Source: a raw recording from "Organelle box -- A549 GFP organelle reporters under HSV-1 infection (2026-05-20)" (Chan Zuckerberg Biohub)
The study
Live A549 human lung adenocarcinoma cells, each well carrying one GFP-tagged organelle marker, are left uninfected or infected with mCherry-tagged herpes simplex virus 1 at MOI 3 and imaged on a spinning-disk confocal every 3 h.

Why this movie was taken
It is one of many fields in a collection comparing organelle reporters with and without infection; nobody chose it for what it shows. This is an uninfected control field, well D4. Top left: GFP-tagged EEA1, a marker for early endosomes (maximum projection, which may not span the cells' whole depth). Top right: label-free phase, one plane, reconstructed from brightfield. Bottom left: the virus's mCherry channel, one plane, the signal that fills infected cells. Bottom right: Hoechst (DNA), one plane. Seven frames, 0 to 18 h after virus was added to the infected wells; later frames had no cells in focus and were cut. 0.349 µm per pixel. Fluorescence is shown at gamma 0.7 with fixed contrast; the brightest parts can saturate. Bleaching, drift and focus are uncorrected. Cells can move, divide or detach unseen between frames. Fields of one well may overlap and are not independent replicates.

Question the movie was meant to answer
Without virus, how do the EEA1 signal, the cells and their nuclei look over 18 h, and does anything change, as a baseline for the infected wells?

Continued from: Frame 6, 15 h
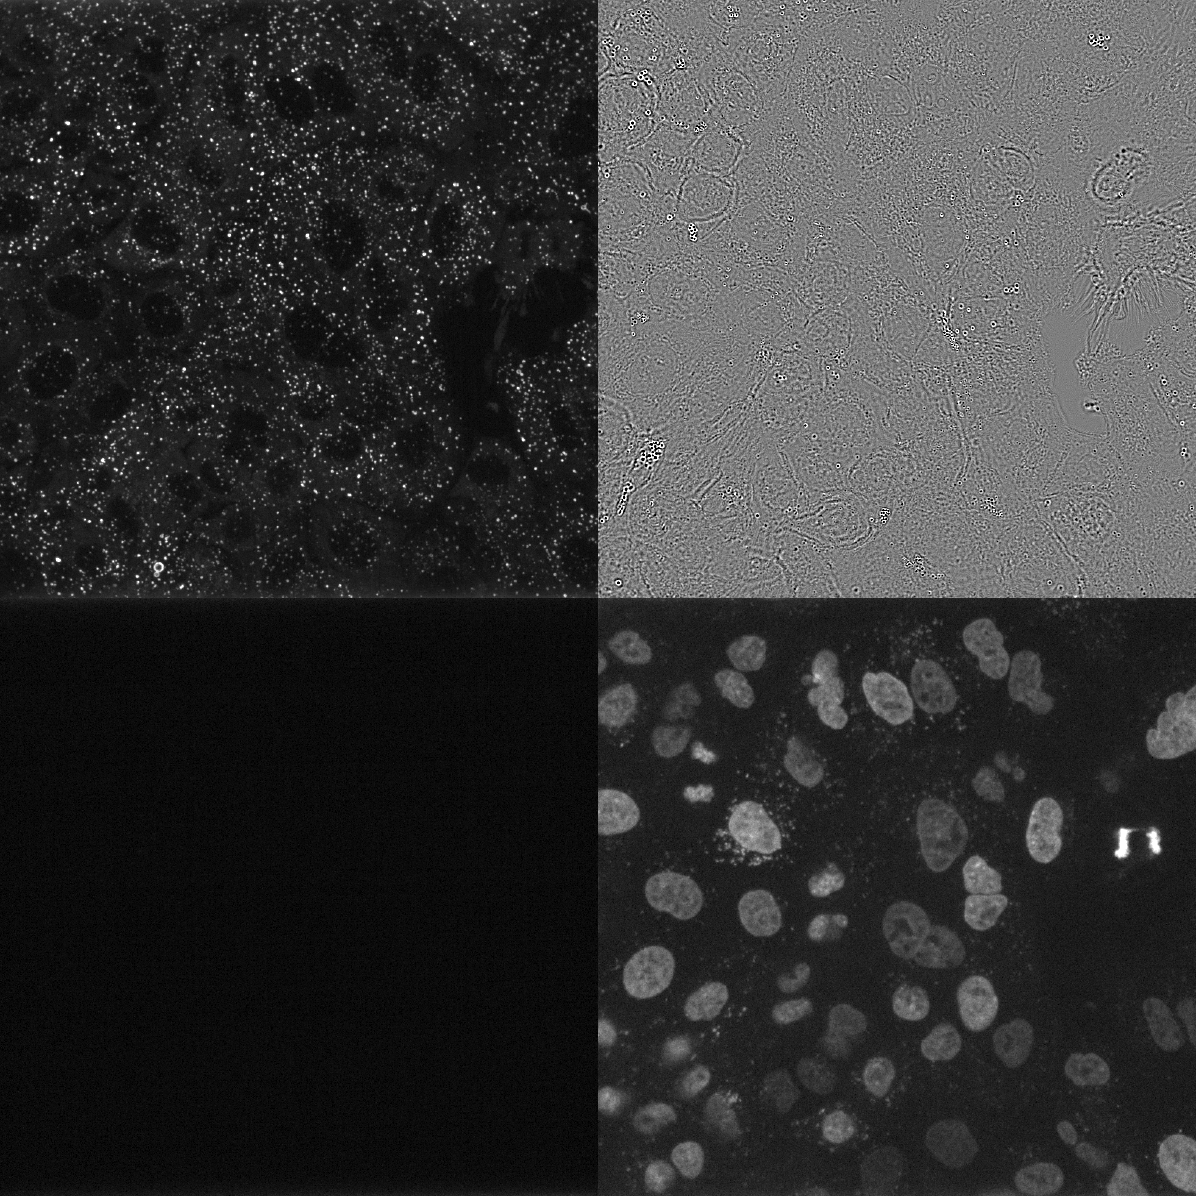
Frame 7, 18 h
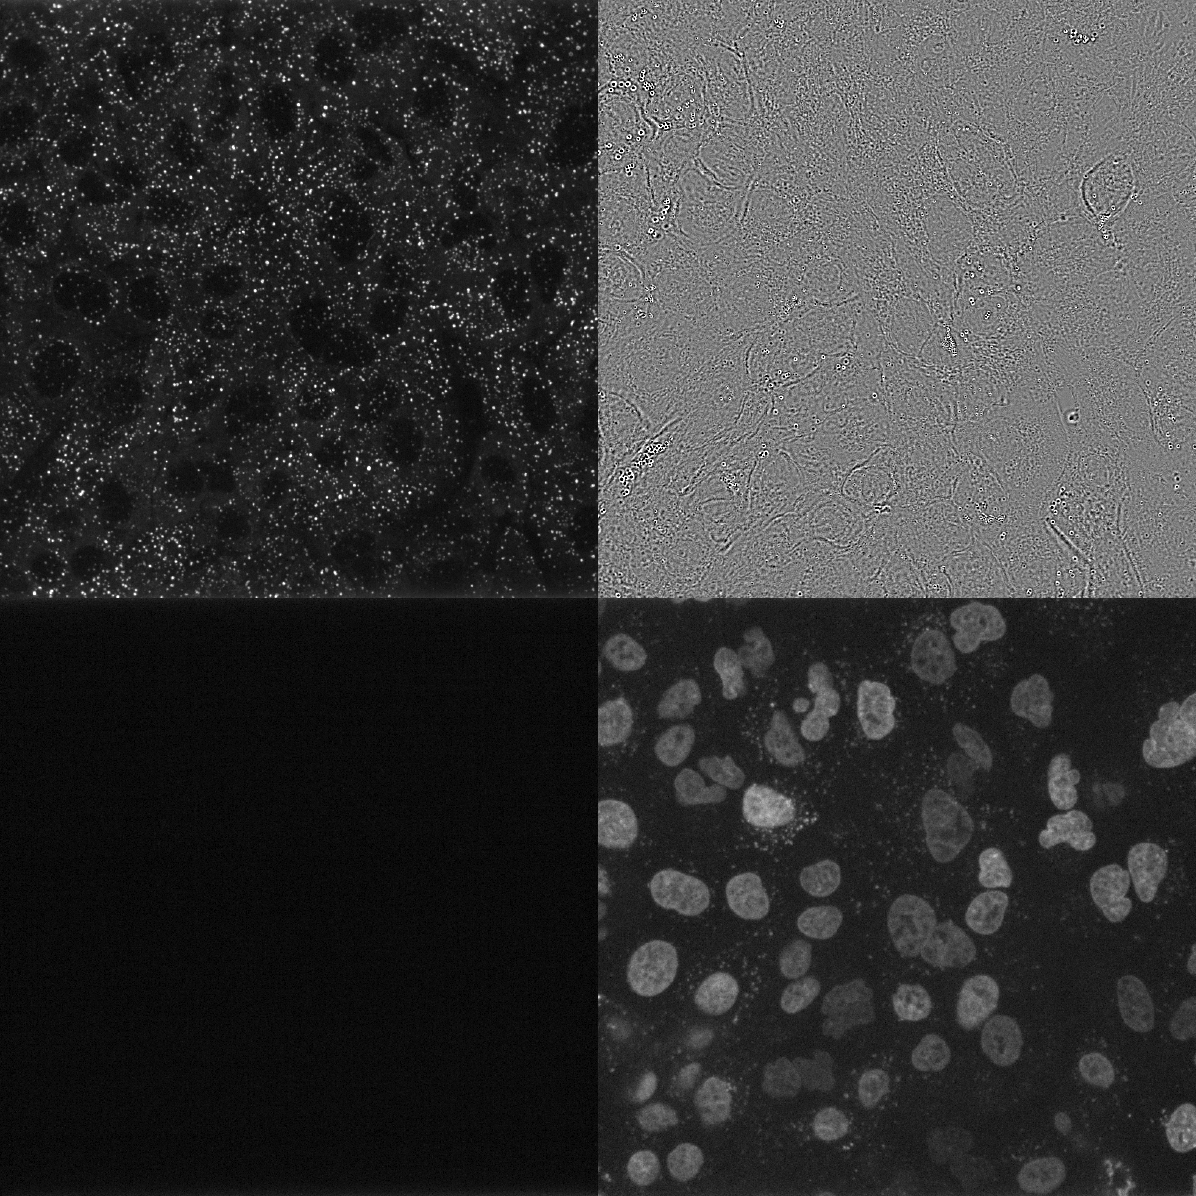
The uninfected cells caught dividing at 15 h have returned to interphase, and another is now entering mitosis. At the lower edge, a nucleus that was in interphase at 15 h has condensed into bright chromatin clumps in a ring, probably prophase or prometaphase, although apoptosis is not excluded because the field cuts it off. The gap-edge anaphase plates are now two expanded, adjoining nuclei, one deeply notched. Many EEA1 puncta surround them, and the re-spread cytoplasm has nearly closed the gap. No DNA strand is visible between them, so the bridge probably resolved, though a thin thread could be missed.

The upper-left pair has also decondensed, into indented nuclei. Just above and left of the gap-edge pair, one elongated nucleus has become two strongly lobed ones, probably from another unseen division. Several pairs from 15 h are now smoother and rounder, so some irregularity probably reflects unfinished nuclear reassembly. The long-standing multilobed nucleus again shows a separate round body beside it, probably a micronucleus, as it did at 6 and 9 h.

The EEA1 ring is gone and may have shrunk, fused or moved. EEA1 otherwise remains dispersed, at about 60–65 puncta per 1000 µm² of cell area as in every earlier frame, and mCherry shows no viral signal: the baseline is a stable early endosome population in a proliferating sheet with frequently irregular nuclei.

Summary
EEA1 cycles between cytosol and early endosomes, where Rab5-GTP and PI3P recruit it to tether vesicles for fusion (PMC12162657). Throughout, these uninfected A549 cells carried many dispersed EEA1 puncta over a faint haze excluded from nuclei. Meanwhile the sheet proliferated. A cell in prometaphase at 0 h had finished by 3 h, others were caught in late mitosis at 3, 9 and 15 h, and one was probably entering mitosis at 18 h. Further divisions were inferred from single nuclei replaced by pairs. Condensed daughter chromatin expanded into interphase nuclei within one 3 h interval, as rounded cells re-spread among puncta. New and spreading cells reduced the bare area from about 16% to under 1% of the field by 18 h, apart from a partial reopening at 15 h beside a dividing cell. Lobed nuclei and a probable chromatin bridge were present from 0 h, the bridge lasting at least 9 h, and more irregular nuclei appeared after divisions. Some later smoothed.

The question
Clearly for visible pattern, only partly for amounts. Without virus, EEA1 stays dispersed and punctate from 0 to 18 h, at about 60–65 puncta per 1000 µm² of cell area, with no sheet-wide clustering or swelling; the 15 h ring was isolated and gone at 18 h. The sheet becomes more crowded, with about 45 nuclei visible at 0 h and 65 at 18 h. Median nuclear area varies without a steady trend, being slightly lower at 15–18 h after several divisions. Lobed nuclei and close pairs recur in every frame and condensed chromatin recurs with division, so none alone indicates infection. The mCherry channel shows no viral signal. EEA1 haze falls by roughly a fifth and the brightest puncta dim slightly. A second field of this well shows the same density and a similar dimming, so bleaching, focus or crowding could explain it. By contrast, in one infected field mCherry is up by 6 h, cells round up or retract, nuclei turn ring-like, and puncta fall to about 15 per 1000 µm² by 21 h. Two fields of one control well cannot establish well-to-well variation, and 3 h sampling cannot show endosome dynamics.

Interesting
1. The two nuclei at the right joined by a probable chromatin bridge approach each other by 12 h and remain touching at 18 h. They may share one cell after failed cytokinesis. The central pair, probably daughters of the 0 h prometaphase cell, abuts from 6 to 18 h and could also be binucleate, but a line in phase between its nuclei may be a cell border. Confidence is low. A membrane marker and faster imaging would test this. Omitting Hoechst would show whether dye or light contributes: a related dye, SiR-Hoechst, causes light-dependent anaphase bridges (PMC10509460).

2. EEA1 puncta persist in every division stage caught here, including the 15 h anaphase cell, where they are somewhat sparse around the chromatin but within the range of interphase cytoplasm. In U2OS cells too, EEA1-positive Rab5 endosomes lie dispersed in the mitotic cytoplasm more than on the spindle (PMC6163544). A brief loss between frames is possible; full-depth imaging every minute with a PI3P probe would test it.

3. Hoechst specks are abundant around only some nuclei and gather into a tail at 9 h, then disperse. In the most speckled cell they coincide, through 12 h, with a barely detectable signal in the mCherry channel that the far brighter nuclei lack, so it is not Hoechst bleed-through. This favours broadly autofluorescent lysosomal material over mitochondrial DNA alone, and means such dots should not be read as virus. An unstained control, LysoTracker and a mitochondrial marker would identify them.

